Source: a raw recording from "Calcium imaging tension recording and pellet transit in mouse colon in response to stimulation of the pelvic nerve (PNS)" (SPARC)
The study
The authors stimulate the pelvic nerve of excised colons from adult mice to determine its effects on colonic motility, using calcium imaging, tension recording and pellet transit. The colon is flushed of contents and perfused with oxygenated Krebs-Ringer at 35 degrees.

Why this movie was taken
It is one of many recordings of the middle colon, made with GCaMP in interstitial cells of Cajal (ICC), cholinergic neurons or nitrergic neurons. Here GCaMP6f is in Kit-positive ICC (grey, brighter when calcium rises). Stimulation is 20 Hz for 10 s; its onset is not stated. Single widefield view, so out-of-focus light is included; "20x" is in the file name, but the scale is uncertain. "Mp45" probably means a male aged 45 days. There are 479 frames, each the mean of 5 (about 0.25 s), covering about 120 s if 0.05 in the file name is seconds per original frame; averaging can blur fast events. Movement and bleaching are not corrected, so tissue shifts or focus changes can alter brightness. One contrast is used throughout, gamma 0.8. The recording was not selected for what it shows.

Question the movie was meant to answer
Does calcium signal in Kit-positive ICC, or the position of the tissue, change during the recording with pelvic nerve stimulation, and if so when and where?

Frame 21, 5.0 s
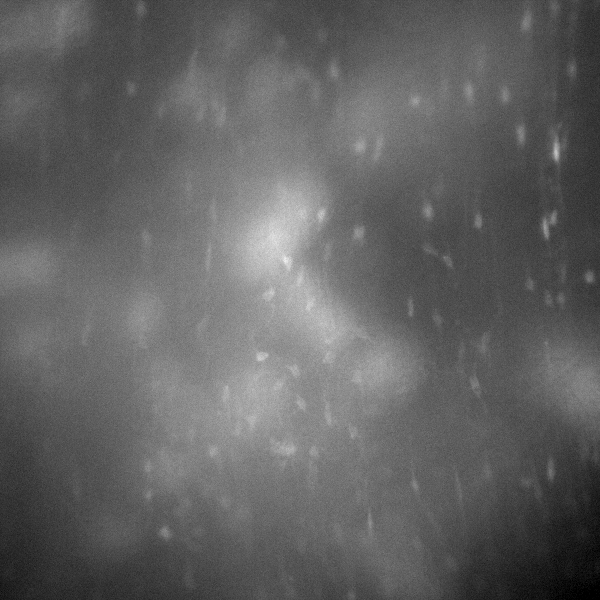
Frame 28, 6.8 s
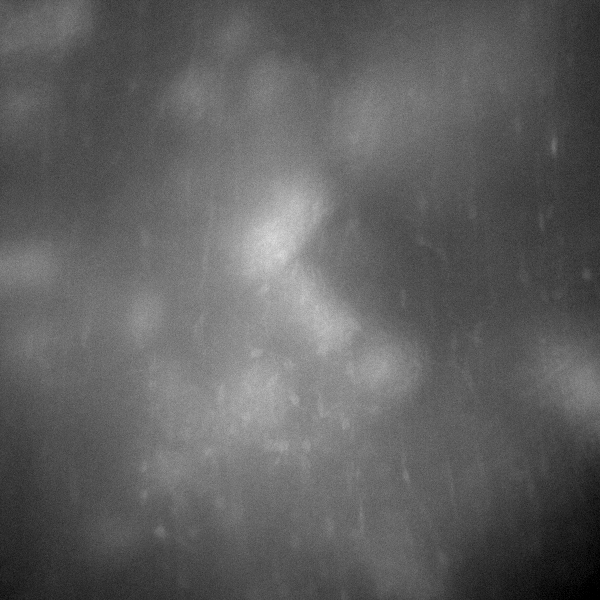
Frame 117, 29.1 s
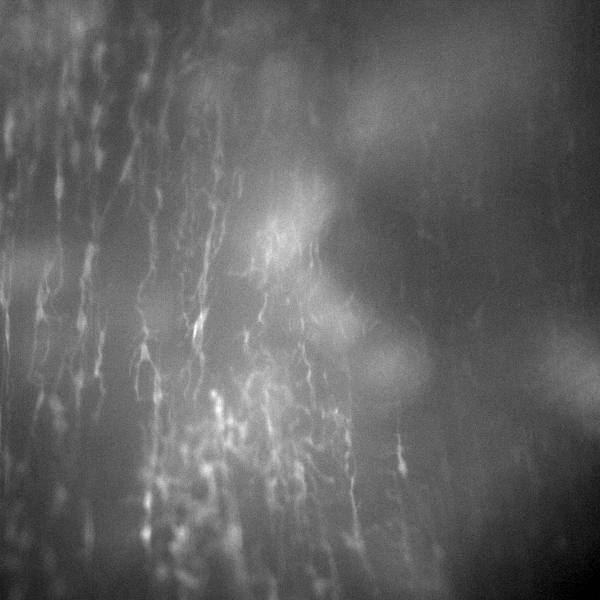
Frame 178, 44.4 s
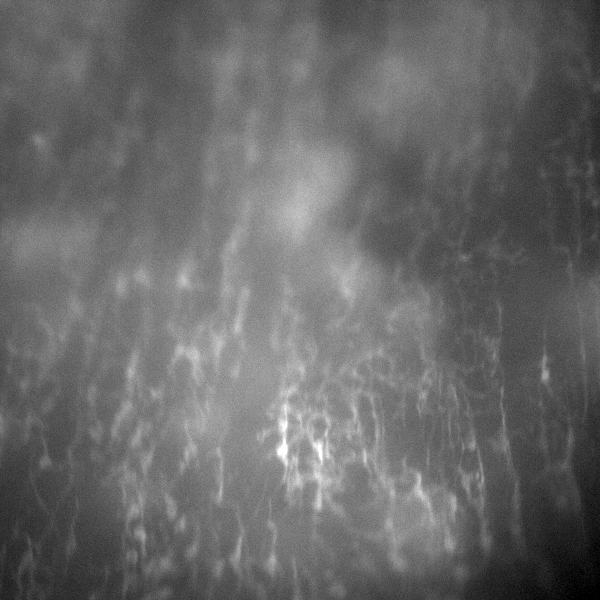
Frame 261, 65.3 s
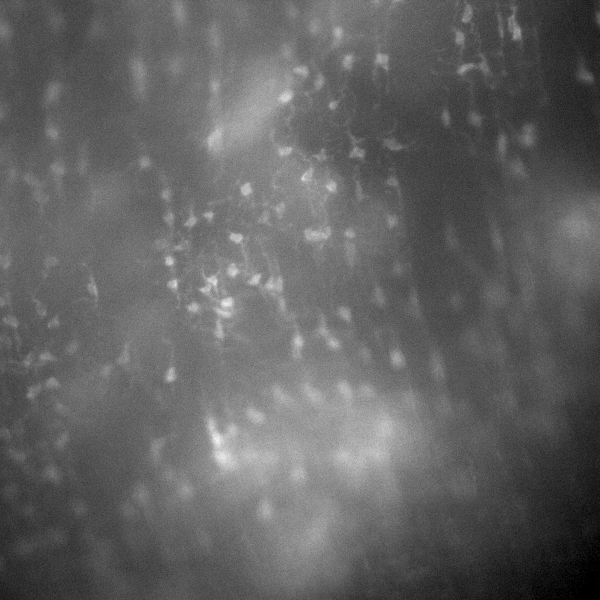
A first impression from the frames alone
The ICC-bearing layer appears to slide over another layer, so the large movement is not the whole wall moving as one sheet. The notes call the hazy patches another layer but do not measure it against the ICC. I compared the multi-lobed profile with the brightest hazy patch by eye on the contact sheets. The two are almost aligned across the cells' axis at 30.6 s. By 40.9 to 47.9 s the profile has moved to the late-recruited side of the patch by roughly a fifth of the field width, while the patch itself shifts only a few percent. The offset is still clear at 58 and 65 s and is mostly gone by 106 to 116 s. The separation along the axis also falls, from about 40% of the field to about 25% between 30.6 and 58-65 s, then recovers. Two hazy patches roughly keep their mutual spacing from 0 to 65 s. Shear between wall layers is the inference. It implies that one muscle layer was pulled relative to its neighbour, and it could strain ICC or neural processes that bridge the layers. Tilt, refocusing or misidentifying the profile could mimic part of it.

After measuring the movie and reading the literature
Colon pacemaker-cell layer slides over another layer
In one recording of one mouse colon, at about the time the pelvic nerve was probably stimulated, the sheet of pacemaker (Kit-positive) cells slid sideways by about a fifth of the picture while blurred structures, probably at another depth, followed only about a quarter as far; most of the offset was undone by the end of the two-minute recording.

First, the limits. This is one large movement in one movie. No depth stack or layer marker exists, so the identity of the blurred layer is untested; no unstimulated recording was compared, so the cause is untested; repetition could not be measured (0 of 4 opened movies usable).

The first reader asked whether the big movement is the gut wall moving as one sheet. The image says it is not. The Kit-positive network lights up in waves, so I matched cell constellations between waves. The same cells were recovered in 18 of 18 key-frame links, with 51-84% of spots coinciding against 16-33% for the best wrong alignment. The comb-like cell is one cell.

Between 36.6 and 40.3 s four of four network patches moved 119-131 px to the right. Over nearly the same interval, compared in frames when the cells are dark, seven of seven blurred patches moved by only about 32 px on average. Compared at one image position, which removes strain within the sheet as a cause, the offset was 3-13 px in the three preceding waves, 106-115 px at 39-40 s, 136 px at 46 s and 34 px at 114 s.

Two of my own measurements disagree. A whole-tile low-pass band gave the haze +103 px, and fully updated templates gave +73 to +88 px. Both work through bright frames where cell light enters the haze. The quiet frames, where the main patch can be seen to shift about 30 px, are why I reject them.

I found what is probably the dataset's paper, PMC11937701. Its preparation is split and pinned mucosa-side down with the oral end left, and the nerve is stimulated from 30 s for 10 s. On that protocol the slide begins about 6.6 s into stimulation and runs toward the anal end. The paper describes some spontaneous neurogenic contractions starting with a rightward movement with longitudinal-muscle calcium. The simplest inference is that longitudinal pull drags the muscle coat over mucosa and submucosa held against the dish.

Tilt is the main rival. The network is hardly foreshortened along the slide (scale 1.03), so tilt alone would need haze hundreds of micrometres deeper. Loose luminal residue also remains possible. Five-frame averaging cannot make the offset, but widefield projection is why the layers cannot be named.

The paper tracks one in-focus region; the parts I read do not compare layers, and limited searches found no measured slip. The general idea is familiar, and pinning may exaggerate it. The practical point is that motion subtraction from one plane may misplace structures in another. A depth-resolved repeat with a mucosal marker would settle it.

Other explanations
1. Tilt or bending of the whole wall (parallax), about 12%. For: the wall contracts and focus varies. Against: ICC scale across the slide axis stays near 1 (1.03 over 130->158), limiting tilt to about 18 degrees if 5% foreshortening is allowed; a 105 px offset then needs haze about 340 px (about 370 um, scale inferred) deeper, yet haze edge sharpness barely changes (0.037 to 0.035). Not excluded, because stretch could offset foreshortening. The decisive test, a depth stack, cannot be run on this file.
2. Haze is loose luminal residue, mucus or surface debris rather than wall: about 10%. For: the colon is only flushed and the patches are unmarked. Against: several patches keep a near-rigid pattern through 146-168 and the same pattern is recognisable at 443-472. Cannot be settled here.
3. Different cells mistaken for the same: about 2%. Against: constellation match and continuous tracking 147-162.
4. Strain within one sheet: under 3% for the x offset. Against: same-place comparison at three patches. It does explain part of the axial change.
5. Haze fixed in the optics: under 2%. Against: patches move up to 120 px vertically and partly return.
6. Haze overlies the ICC (serosal side): possible within the slip explanation, cannot be told.
7. Averaging, projection or display: five-frame averaging blurs up to about 14 px per frame during the slide but cannot create a 100 px difference between quiet frames; there is no splice, as ICC tracking is continuous; contrast and gamma do not move objects. Widefield projection does matter: it mixes depths, contaminates the haze with ICC light and hides which layer is which.

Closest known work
PMC11937701 (opened), the nearest: same preparation and PNS; reports total movement of one ROI (308 um spontaneous neurogenic; 35.6 um phasic), in some videos rightward first then local contraction, incomplete return. What is left as new: the displacement of the ICC layer relative to a second structure, its size and its slow recovery.
PMC7806270 (opened at passages): submucosal ICC of mouse proximal colon adhere to submucosa; submucosa was separated from muscle to avoid movement artefact; tissue displacement is plotted. Differs: no sliding between layers measured.
PMC8206791 (abstract only): contractions shape the developing enteric nervous system; no interlayer slip in the abstract.
Sliding of muscle over mucosa through loose submucosa is a familiar idea from general knowledge; I found no paper measuring it here, from a limited search of open papers.

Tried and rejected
Whole-field two-band flow as a layer separator: in the main movie 147-162 it gave haze +103 px against ICC +119 px, because ICC light leaks into the low-pass band; discarded, and not used as a null elsewhere. Fully updated haze templates: +73 to +88 px, drifting onto ICC in bright frames. Trough-only chaining loses P2, P3 and P5 after frame 172 because motion exceeded the search window, so later offsets rest on the slowly updated continuous track, of which P1 is best (NCC at least 0.92 at post-slide key frames). In that track P2 slides onto P1 after about frame 200, P4 hit the image edge, P6 followed the ICC and then hit the top edge; none is used. P3 and P5 late values may include drift, so the spread at 114 s (20-57 px) is partly error. Other Kit movies: ICC too blurred to track.

